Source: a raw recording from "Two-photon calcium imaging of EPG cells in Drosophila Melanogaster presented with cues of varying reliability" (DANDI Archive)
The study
The authors image EPG neurons, the head-direction (compass) cells of the Drosophila central complex, in head-fixed flies walking on an air-supported ball, and ask how cue reliability shapes the head-direction signal and how cues are combined and learned.

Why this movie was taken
It is one of many recordings; this block has wind as the only direction cue, in closed loop (it moves with the fly's own turns), before a block pairing stripe and wind. Adult female, fly 30, 60D05/GCaMP7f; GCaMP7f brightens with calcium, a proxy for activity. The protocerebral bridge, a row of glomeruli in which each half maps the full circle of directions, runs across the frame. Top: fluorescence, mean of 12 planes. Bottom: same view, rise above each pixel's 20th percentile in the clip; leftover brain movement also shows. 183 frames, 0 to 59.47 s, about 0.33 s apart, each averaging 3 volumes; motion-corrected, smoothed, fixed contrast, rotated, possibly mirrored; scale not recorded. Excerpt with the most turning of three random ones. Ball heading (cumulative degrees, sampled every 1.5 s): 0 at 0 s, 165 at 7.5 s, 39 at 18 s, -239 at 25.5 s, -531 at 34.5 s, nearly constant to 54 s, -542 at 58.5 s.

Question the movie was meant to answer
Where along the bridge is calcium activity, and how, if at all, does its position or strength relate to the fly's heading when wind is the only cue?

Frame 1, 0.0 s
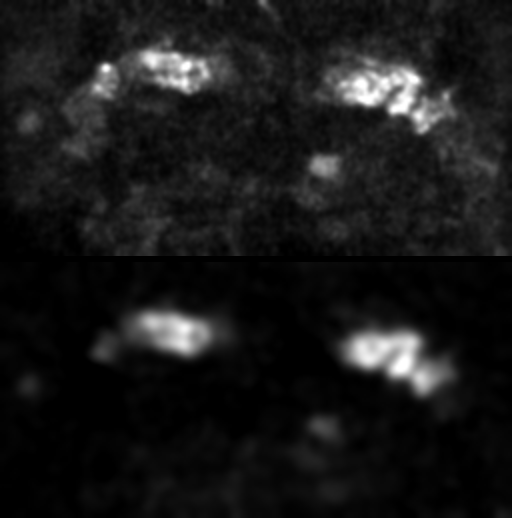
EPG neurons are the fly's compass cells. Each has dendrites in one wedge of the ring-shaped ellipsoid body and sends an axon to one glomerulus of the protocerebral bridge, so each half-bridge carries its own copy of the full circle of directions. In other work, recurrent excitation and broad inhibition, partly from Delta7 neurons in the bridge, hold activity to one bump, and PEN neurons shift it when the fly turns. Ring neurons bring in sensory cues, including wind, as inhibition whose synapses can be relearned. Here wind is the only external cue, so the test is whether it, together with self-motion signals, keeps the bump tied to heading.

At this moment the compass holds a single, confident direction, written twice: one group of neighbouring glomeruli is active in each half, while the midline and outer arms stay quiet. The small glomerulus just lateral to the left-hand group is bright in raw fluorescence but rises only weakly above its own baseline, so much of its light is probably resting GCaMP7f. The isolated spots off the bridge are probably somata or neurites. Heading is defined as zero here, and the bump-to-heading offset is arbitrary in each fly, so only movement during turns can show tracking.

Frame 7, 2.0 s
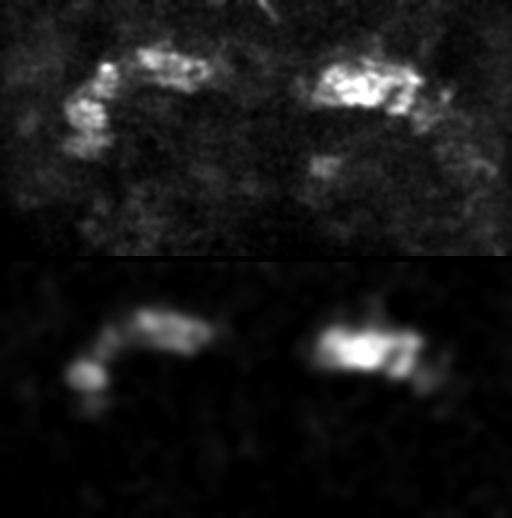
The compass is updating: after a brief, small shift the opposite way, activity moves along the bridge by roughly one glomerulus. By 0.3 to 0.7 s, calcium has spread slightly outward in the right half, but from 1.0 s this reverses. The outer right glomeruli then fade while their inner neighbours brighten toward the midline. In the left half the inner group dims as a glomerulus far out on the arm lights up, clearly by 2.0 s.

The two copies therefore move the same way across the bridge, as expected if one bump rotates around the ring, and unlike a general gain change, which would raise or lower both together. PEN input during a turn probably drives it. The left copy now looks broad, probably because GCaMP7f decays slowly and each frame averages three volumes, though real widening is possible. Heading has already reached 60 degrees at 1.5 s, when the bump is only about 20 degrees from its start; by 2.0 s it is about 50 degrees away. The fly has turned and the bump is following, at first with a delay, some of which is probably slow calcium.

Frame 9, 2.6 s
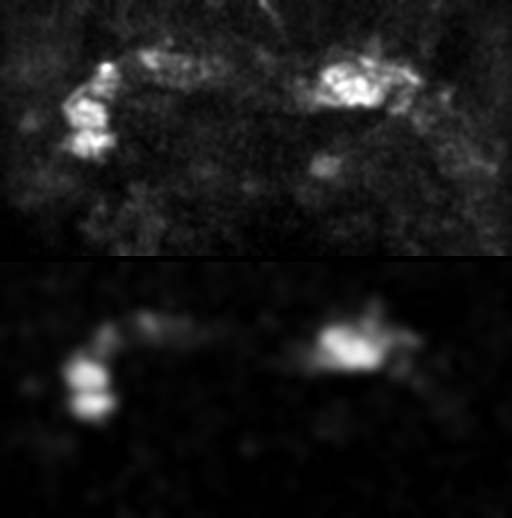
The bump keeps rotating the same way, and the left copy completes its handover to the outer arm. The far-out glomerulus that lit first strengthens by 2.3 s, and its outer neighbour follows, nearly matching it by 2.6 s. This order suggests a sweep through neighbouring EPG cells rather than a jump. The small glomerulus between the old and new groups rises only slightly as the bump passes; it has the brightest resting fluorescence on the bridge, so its weak response is not explained by too little labelled axon.

The inner left group loses most of its signal by 2.3 s, so those cells have probably almost stopped firing, with Delta7-type inhibition a likely contributor. Meanwhile the right copy retreats from its outer glomeruli and contracts around the inner group. Both copies are now more compact, which supports the earlier breadth being mainly a transition with lingering calcium. With each glomerulus scaled to its own range, the two halves have travelled about the same distance, roughly 100 degrees from the start, so they agree on one direction. Heading rises from 60 degrees at 1.5 s to 138 at 3.0 s, and the bump is catching up with it.

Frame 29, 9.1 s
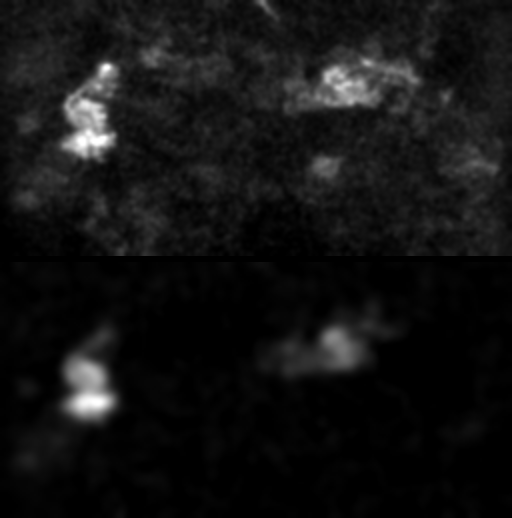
The compass does not keep rotating one way: it holds, backs up by about one glomerulus, then resumes the earlier direction, and the fly's heading does the same. Until about 4.9 s both copies stay compact. By 5.9 s the outermost left EPG glomerulus has almost gone quiet and weak calcium returns farther in, while the right copy strengthens and spreads outward. From 6.9 s this reverses. By 8.2 s the outermost left glomerulus is the brightest, and the right copy fades as weak activity extends toward the midline, persisting at 9.1 s.

Because one side rises as the other falls, a global loss of drive is unlikely. More probably the bump shifts toward right-hand medial glomeruli that give a weaker signal, perhaps through less labelled axon.

Heading goes from 138 degrees at 3.0 s to 72 at 6.0 s and 165 at 7.5 s; the bump, at 45 degrees per glomerulus, goes from about 110 to 60 and then 130. Matching a reversal is stronger evidence for tracking than a single drift. Heading then stays flat to 9.0 s, and the bump holds its place without collapsing. Wind and self-motion remain inseparable here.

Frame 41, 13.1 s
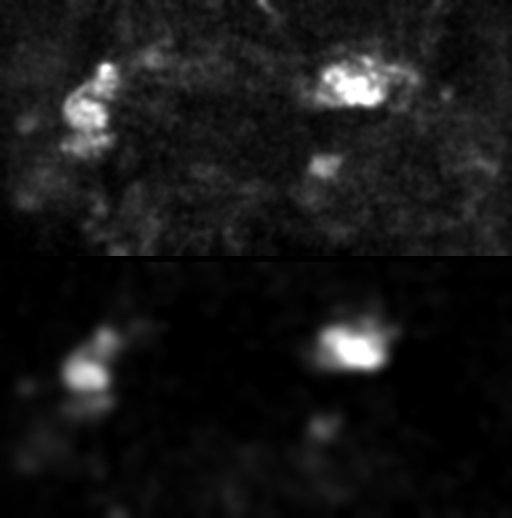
The compass bump reverses, moving back toward where it started. It mostly holds until about 10.5 s, then the two copies begin to shift together. In the left half, the outermost EPG glomerulus fades, most clearly from 11.8 s. Its inner neighbour becomes the peak, and the small glomerulus farther in rises modestly. In the right half, the weak medial activity withdraws while the main group brightens strongly, its peak moving outward.

PEN input during an opposite turn probably drives this, with inhibition silencing the cells left behind. The right copy's recovery as it leaves the medial glomeruli supports position-dependent signal strength, though extra drive could add to it.

The backward step, roughly one left glomerulus, matches heading, which stays at 163 degrees until 10.5 s, then falls to 126 at 12.0 s and 84 at 13.5 s; the bump moves from about 136 to 90 degrees by 13.1 s. It leaves its hold when the fly starts to turn, which supports tracking. The spot off the bridge rises from 10.5 s, before most of the shift, then stays fairly steady. Its rises go with those of the tissue below the bridge, so brain movement is the likelier cause, not a second bump.

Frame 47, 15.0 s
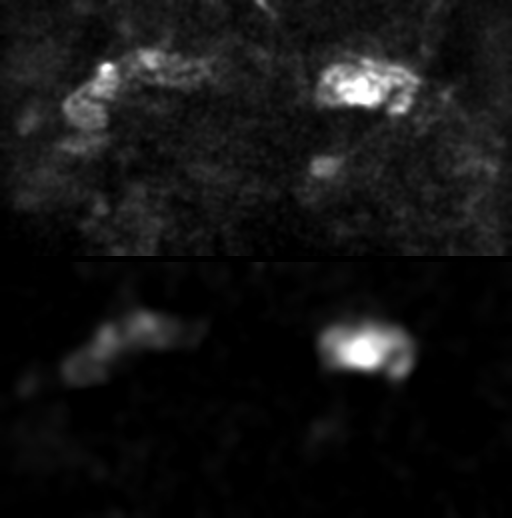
The compass continues rotating back toward its starting position, again in both halves together. In the left half, the outermost EPG glomerulus is nearly silent by 13.7 s and its inner neighbour fades steadily. The inner group, nearly silent since 2.6 s apart from a weak return around 6 s, rises from 13.4 s and leads by 14.7 s, with weak activity reaching toward the midline. In the right half, activity spreads outward, recruiting a further outer glomerulus from 13.7 s, while the peak shifts slightly outward and stays strong.

This gradual handover again looks like a sweep, probably driven by PEN input. The left copy is broad and weak, partly because the bump is centred near the small glomerulus whose response is always weak; the strong right copy argues against failing compass drive.

Heading is 84 degrees at 13.5 s and 50 at 15.0 s, and the bump lies about 80 and 50 degrees from its start at those times. During this slow turn of about 23 degrees per second, position and heading agree closely. The off-bridge spot's rise largely disappears at 13.7 to 14.1 s together with diffuse haze around it, favouring brain movement.

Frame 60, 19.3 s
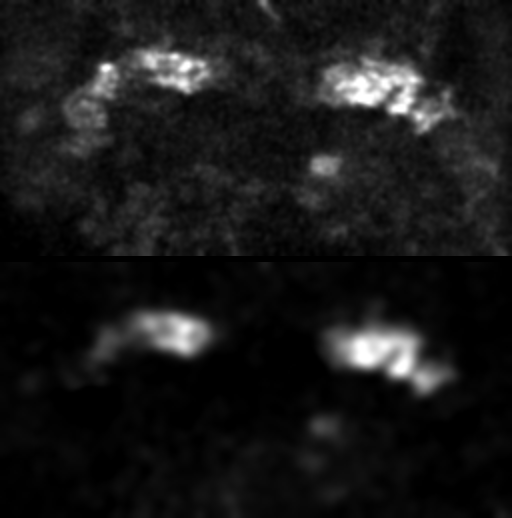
The compass pauses, then rotates onward in the same direction as the preceding return. From 15.0 to 18.0 s both EPG copies largely hold, apart from a small rise in an outer left glomerulus at 17.0 to 18.0 s. By 18.6 s the inner left group brightens toward the midline, while the right copy recruits a glomerulus farther out. By 19.3 s both gains are stronger, the outer left arm has faded and the right copy's medial edge has dimmed. PEN input probably resumed the push as the fly turned.

The left copy stayed broad and weak for three seconds while the bump barely moved, so lingering calcium is an unlikely main cause; a bump centred on weakly responding glomeruli fits better.

The pause is the fly's own: heading is 50, 51 and 39 degrees at 15.0, 16.5 and 18.0 s, with the bump about 50 degrees from its start throughout. Heading then drops to -42 degrees at 19.5 s, roughly 54 degrees per second. The bump follows in the same direction but at about half that speed, so a gap of some 45 degrees has opened by 19.3 s, part of it probably calcium decay. Wind and self-motion remain inseparable.

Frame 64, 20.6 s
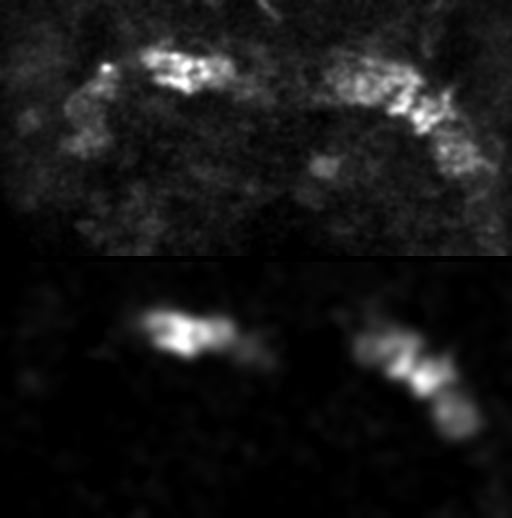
The compass keeps rotating the same way and passes its starting direction, but more slowly than the fly turns. In the right half, the medial EPG glomeruli dim from 19.6 s while a far-outer glomerulus, silent before, begins to rise at 19.9 s. The peak passes to the glomerulus just inside it by 20.3 to 20.6 s. In the left half, the outer arm's rise disappears, the inner group strengthens, and weak calcium reaches the next glomerulus toward the midline by 20.3 s.

Recruitment at the leading edge precedes complete silencing behind, as expected if PEN input drives a sweep while inhibition and calcium decay clear the old position. The right copy's breadth is therefore probably partly transitional.

The bump moves about 70 degrees between 19.3 and 20.6 s, roughly 55 degrees per second. Heading falls from -42 at 19.5 s to -175 at 21.0 s, about 89 degrees per second, so the direction fits tracking but the bump falls behind, by some 80 degrees at 20.6 s. Allowing for calcium decay barely shrinks the gap near 21 s, so the EPG bump itself probably lags. The off-bridge spot's rise collapses at 20.3 s without a matching jump in the bump, so it still does not look like part of the compass signal.

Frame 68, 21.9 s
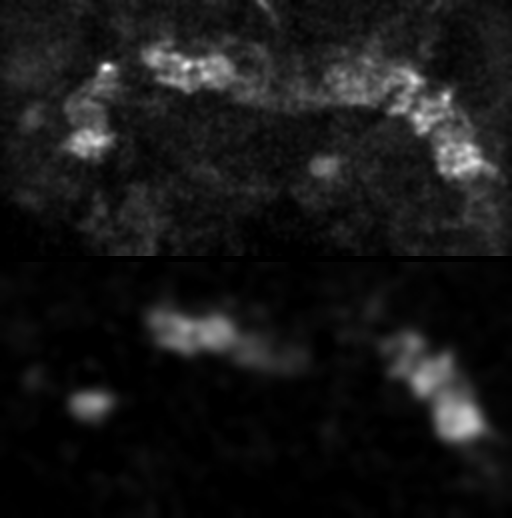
The compass bump is now crossing the seam in the left half's map, where direction continues from the medial end to the outer end. From 20.9 s calcium spreads toward the midline as the inner left EPG group begins to fade, and from 21.2 s the outermost left glomerulus lights and strengthens steadily. The arm between stays quiet and the right copy keeps moving outward, its far-outer glomerulus overtaking its neighbours by 21.6 to 21.9 s. A reversal should have swept back through the arm and moved the right copy inward, so the two separated left patches are probably one bump wrapping around the ring.

Calcium peaks near 21.2 s, then drops in much of both copies by 21.9 s, most in the inner left group. The fall comes as the fly's turn slows, heading going from -175 degrees at 21.0 s to only -209 at 22.5 s, so weaker turn-related drive is plausible; handover to weakly labelled medial glomeruli may add to it.

The bump is about 115 degrees past its start while heading is near -195, so it trails by roughly 80 degrees and is still moving toward it.

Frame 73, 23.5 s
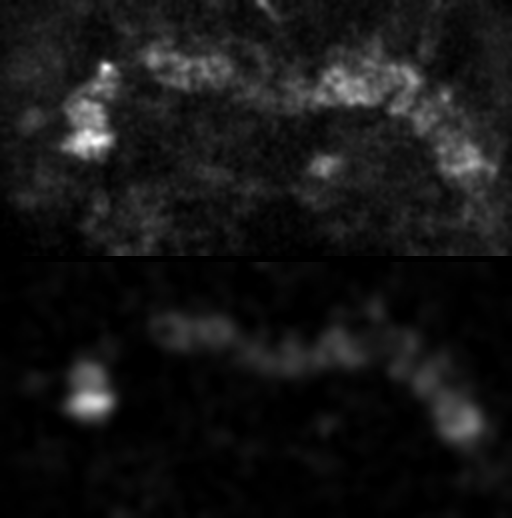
The bump completes its wrap in the left half and begins one in the right, catching up with a turn that has mostly ended. In the left half, the outermost EPG glomerulus strengthens and its inner neighbour joins from 22.5 s, while the inner group fades. In the right half the arm dims, fastest between 22.2 and 22.5 s, and medial glomeruli rise weakly, though unevenly, from 22.5 s; the far-outer glomerulus remains that half's peak.

The left outer arm brightens as the right copy weakens, so drive has not failed everywhere. Yet even with each glomerulus scaled to its own range, activity is spread over much of the ring, with the peak down by about a third from 21.2 s. The bump is therefore probably really broad here, from old calcium, newly active cells or both, besides passing weakly responding medial glomeruli.

Heading changes only from -209 degrees at 22.5 s to -221 at 24.0 s, while the bump moves about 60 degrees from 21.9 s and still trails by some 45. Its continued travel is too fast to be driven by the present slow turn alone; delayed integration or a pull from the wind cue could close the gap, and these frames cannot tell which.

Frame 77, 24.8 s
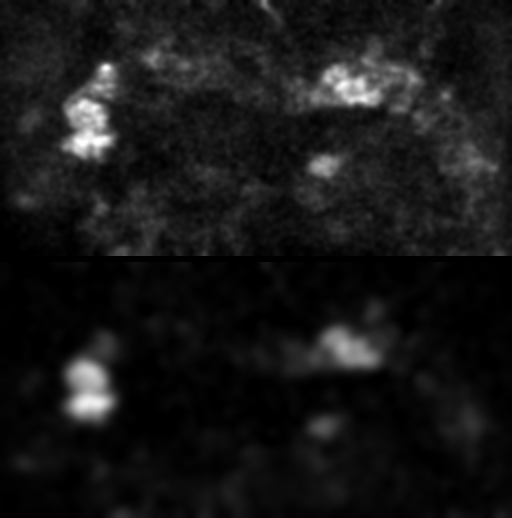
The compass bump completes its wrap in the right half, becomes compact again and catches up with heading. There, the far-outer EPG glomerulus fades steadily while the main inner group brightens from 23.9 s and dominates by 24.2 s; weak medial activity beside it remains as a trailing edge. In the left half, the old inner group falls nearly silent as the inner of the two outermost glomeruli strengthens to match its neighbour. Both copies still move the same way round, while inhibition probably clears the old position.

The right copy's recovery shows that its faint, broad pattern was transient, a low point between the fast turn and the settled bump.

The layout now resembles that at about 11 s, after one circuit of the ring. Heading is about -231 degrees, or 129 on the circle, close to the 126 to 150 at that earlier time, so similar headings again give similar positions. The bump moved about 60 degrees since 23.5 s while heading moved only about 15, and the gap of nearly 100 degrees left by the turn at 21 s has closed. The lag was therefore temporary, not a lasting change of offset. Wind and self-motion remain inseparable.

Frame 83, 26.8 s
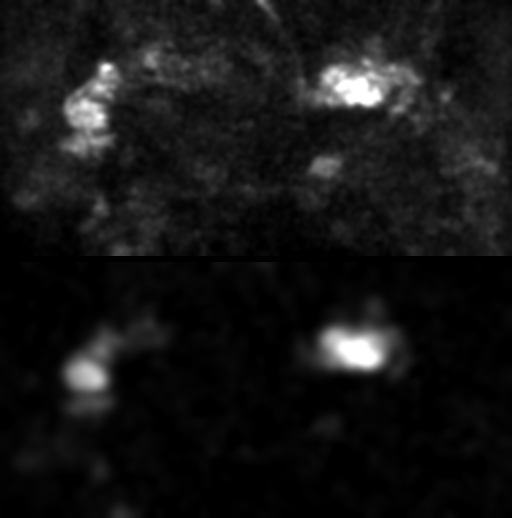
The compass pauses briefly, then rotates onward in the same direction into its second circuit. Until 25.5 s both EPG copies hold their positions while the right half's far-outer remnant fades. From 25.8 s the outermost left glomerulus dims and its inner neighbour becomes the peak. The small glomerulus farther in then rises, and weak calcium reaches the inner group by 26.8 s. In the right half, the medial trailing edge withdraws as the main group brightens strongly, its peak shifting slightly outward.

This repeats the handover at 11.8 to 13.4 s, including the strong right copy. The recurrence supports position-dependent signal strength, though extra drive during the turn could add to it. PEN input probably pushes the bump again while inhibition clears the cells behind.

Heading falls from -239 degrees at 25.5 s to -294 at 27.0 s, about 37 degrees per second; the bump moves about 30 degrees per second and stays within 20 degrees of it. At this moderate speed it keeps up, unlike in the faster turn at 20 to 21 s. The off-bridge spot fades as the nearby right copy brightens, so it still does not behave like part of the bump.

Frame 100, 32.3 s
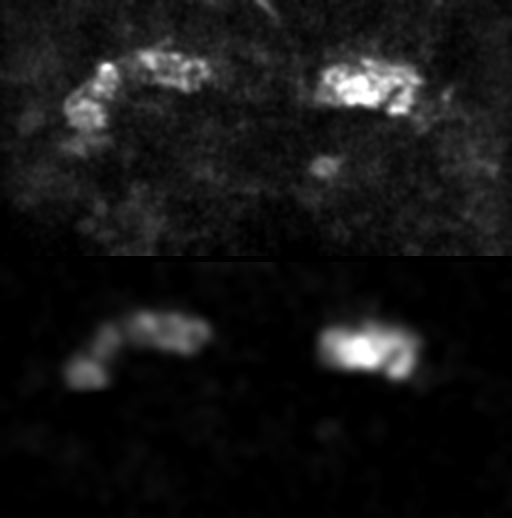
The compass bump steps back with the fly, resumes its earlier direction, then stalls. By 27.8 s the left copy's outermost EPG glomerulus fades as calcium rises in the inner group. At 28.8 to 29.4 s this reverses, and the right copy retracts its outer edge too. Heading itself turns back, from -294 degrees at 27.0 s to -258 at 28.5 s, so this is a real rotation of about 20 degrees and not local noise. From 30.4 s the sweep resumes: the left outer arm weakens, calcium extends toward the midline, and the right copy recruits its outer glomeruli, probably under renewed PEN drive. At 32.3 s the left outer arm is above its 31 s low while the inner group keeps rising, so that copy is broad, as it was at 17 to 18 s.

From 30.7 to 32.3 s the bump hardly moves, whereas heading goes from -280 degrees at 30.0 s to -344 at 31.5 s and -402 at 33.0 s. A gap of about 60 degrees has opened again. Some of it is probably slow calcium, but the partial return of the outer left arm at 31.7 to 32.3 s suggests that the bump is sticking, not merely being read late.

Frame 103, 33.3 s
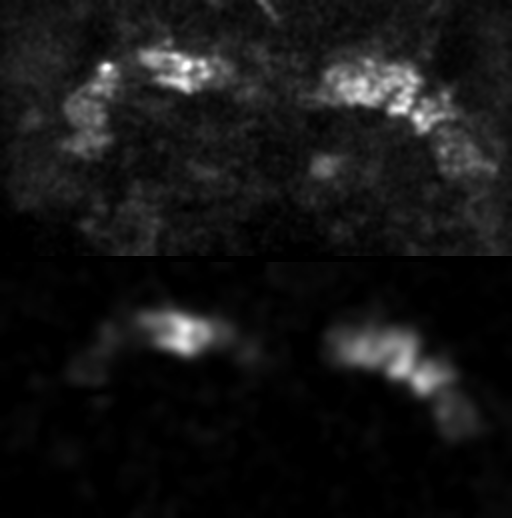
The bump breaks out of its stall and sweeps quickly, the same way in both copies, behind a fast turn already under way. In the right half, the EPG glomerulus just outside the main group lights weakly by 32.7 s. It then strengthens to rival the main group's outer edge at 33.3 s, while the next one outward begins to rise at 33.0 s. The main group dims from its medial side. In the left half, the outer arm nearly falls silent as the inner group brightens and its activity reaches toward the midline.

This ordered recruitment supports a sweep through neighbouring cells, probably under stronger PEN drive. The right copy is broad because its leading edge advances faster than calcium clears behind. As left rises while right falls, overall loss of drive is unlikely.

The layout resembles that at about 20.3 s, one circuit earlier and also during a fast turn. Heading is -402 degrees at 33.0 s and is falling at about 86 degrees per second toward -531 at 34.5 s; the bump, near -380 at 33.3 s, is about 50 degrees behind.

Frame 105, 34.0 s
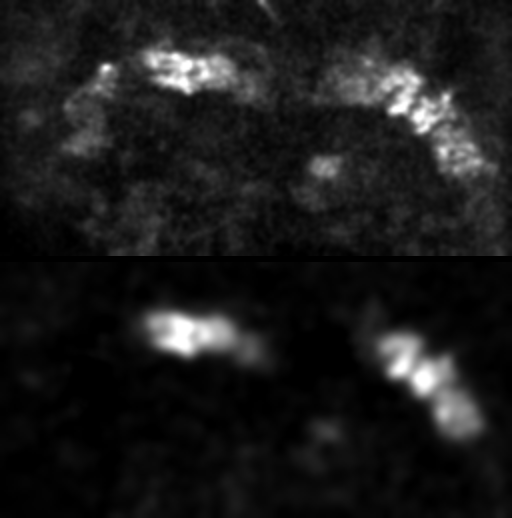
The fast turn continues: the compass bump sweeps the same way in both halves and becomes stronger and cleaner rather than weaker. In the right half, the medial EPG glomeruli of the main group fade to near silence by 34.0 s. The group's outer edge, probably a separate glomerulus, brightens with its outer neighbour, and the far-outer glomerulus rises steadily. In the left half, the last outer-arm activity is gone by 33.7 s while the inner group brightens and successive glomeruli toward the midline are recruited.

PEN input probably drives the leading edge, with inhibition and calcium decay clearing the rear. Strong signal in both copies during fast movement shows that turning need not weaken the bump. It was also strongest at about 21.2 s, at the end of the previous fast turn, and faded only as that turn slowed.

The sweep covers roughly one glomerulus in 0.7 s, about 65 degrees per second, against about 86 for heading. The seam is still uncrossed: the outermost left glomerulus stays silent. The bump therefore trails heading, by roughly 60 degrees.

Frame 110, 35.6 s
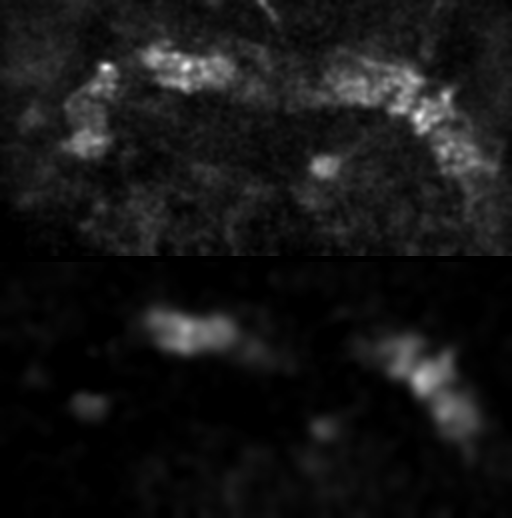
The compass bump stops sweeping and weakens almost in place, as heading becomes constant from 34.5 s. Both EPG copies dim together and gradually from 34.3 s, while the right peak stays in the same glomerulus and the left inner group remains dominant. Unlike earlier handovers, no bright counterpart replaces the loss, so compass drive has probably really fallen. In other work EPG peaks in the bridge grow with turning speed (PMC5440168), so reduced PEN drive is plausible. Lack of turning cannot be the whole cause, because the bump stayed strong while heading was flat from 7.5 to 10.5 s; the fly may have stopped walking altogether, which heading cannot show.

The outermost left glomerulus rises weakly from 34.6 s and becomes clear by 35.6 s, perhaps a slow creep across the seam or broadening as the peak weakens.

Heading stopped at -531 degrees, and the bump is near -440, about two glomeruli short. Allowing for calcium decay does not remove this gap. A similar one followed the fast turn at 21 s and closed within about four seconds, so a lag fits better than a drift in offset.

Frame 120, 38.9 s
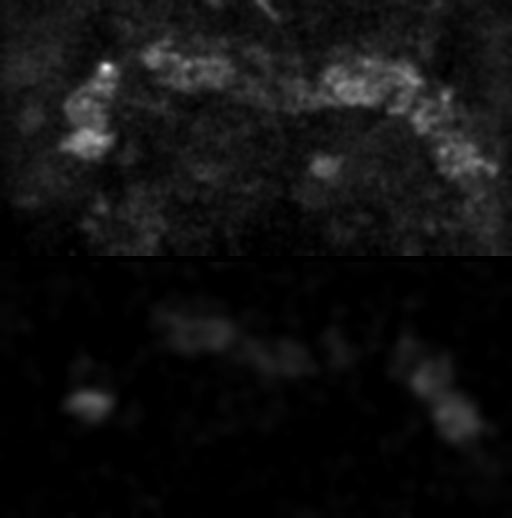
The compass signal keeps weakening while its bump creeps slowly onward in the old direction, although heading is constant. Both EPG copies dim, fastest between about 36.3 and 37.3 s. In the right half, the peak glomerulus and its medial neighbour fade more than the far-outer one, which matches or slightly exceeds them by 38.2 to 38.9 s. In the left half, the inner group becomes faint, weak calcium extends nearer the midline, and the outermost glomerulus is clearly brightest by 38.9 s after a slight dip at 36.3 s.

The outermost left glomerulus gains calcium while the others lose it, so the creep is not only uneven decay and favours a slow seam crossing over simple broadening. Because the overall fall is not replaced elsewhere, reduced drive in a fly that has stopped is likely, beyond calcium decay.

The bump moves about 50 degrees, and its gap from the stopped heading shrinks from roughly 90 to about 35 degrees. With no turning now, fresh PEN input is a less likely cause. Wind may be pulling the bump toward the direction it is tied to, or earlier turn signals may still be settling; drift that happens to run the right way would look the same.

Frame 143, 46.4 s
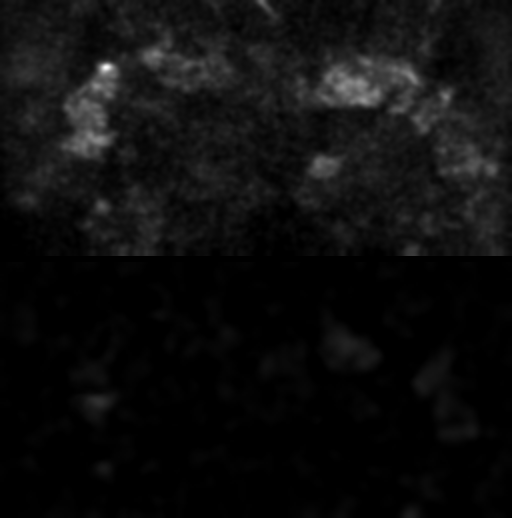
The compass signal falls close to baseline while heading stays constant, so in this fly a wind cue that no longer moves does not sustain a strong bump. The loss is uneven. The left inner EPG group fades by 41.5 s and is nearly silent by 46.4 s. The right outer pair dims, almost disappears at 43.8 s, partly returns at 45.1 s and weakens again. The left outermost glomerulus also fades but stays weakly active throughout. No strong group replaces them, so drive to the EPG network has probably dropped, perhaps because the fly is standing still, although heading cannot show whether it still walks forward. The bump stayed strong during three seconds of flat heading at 7.5 to 10.5 s, so either a longer stop or a different walking state matters.

Faint calcium in the right main group comes and goes from about 43.8 s, exceeding the outer pair in some frames and not in others, including 46.4 s. It is too small and brief to show that the bump has moved. From about 40 s the residual activity stays near the seam, scattering around the position expected from heading, so the catch-up seems finished. Edge-like patches suggest that brain movement contributes at this level.

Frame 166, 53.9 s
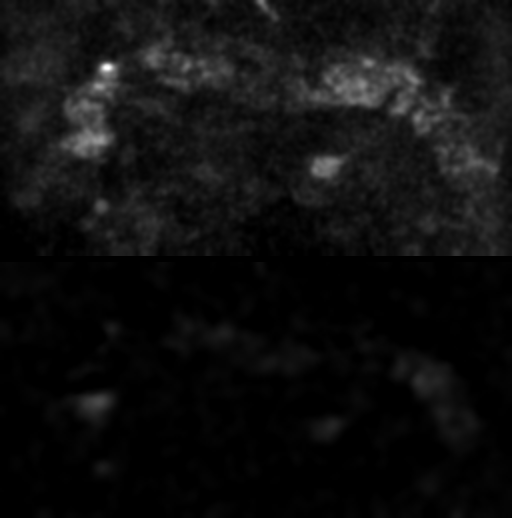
The EPG network stays near baseline while heading is constant, then regains a little signal by 53.9 s. The left outermost glomerulus remains weakly active throughout. The right outer pair nearly fades at 47.7 s, then fluctuates without a trend, low again at 52.0 s, until its inner member brightens at 52.6 s and more clearly at 53.9 s. Faint calcium also flickers around the left inner group and midline, and is broader at 53.9 s.

The weak pattern is close to that at 38.9 s: the residual bump probably stays near the seam, held by residual recurrent excitation or the steady wind. Over this interval it shows no steady drift, but with so little signal its position is uncertain by about half a glomerulus or more, so the two explanations cannot be told apart.

The late rise could be renewed drive as the fly becomes active, although heading has not yet changed. The off-bridge spot brightens too, so brain movement may contribute.

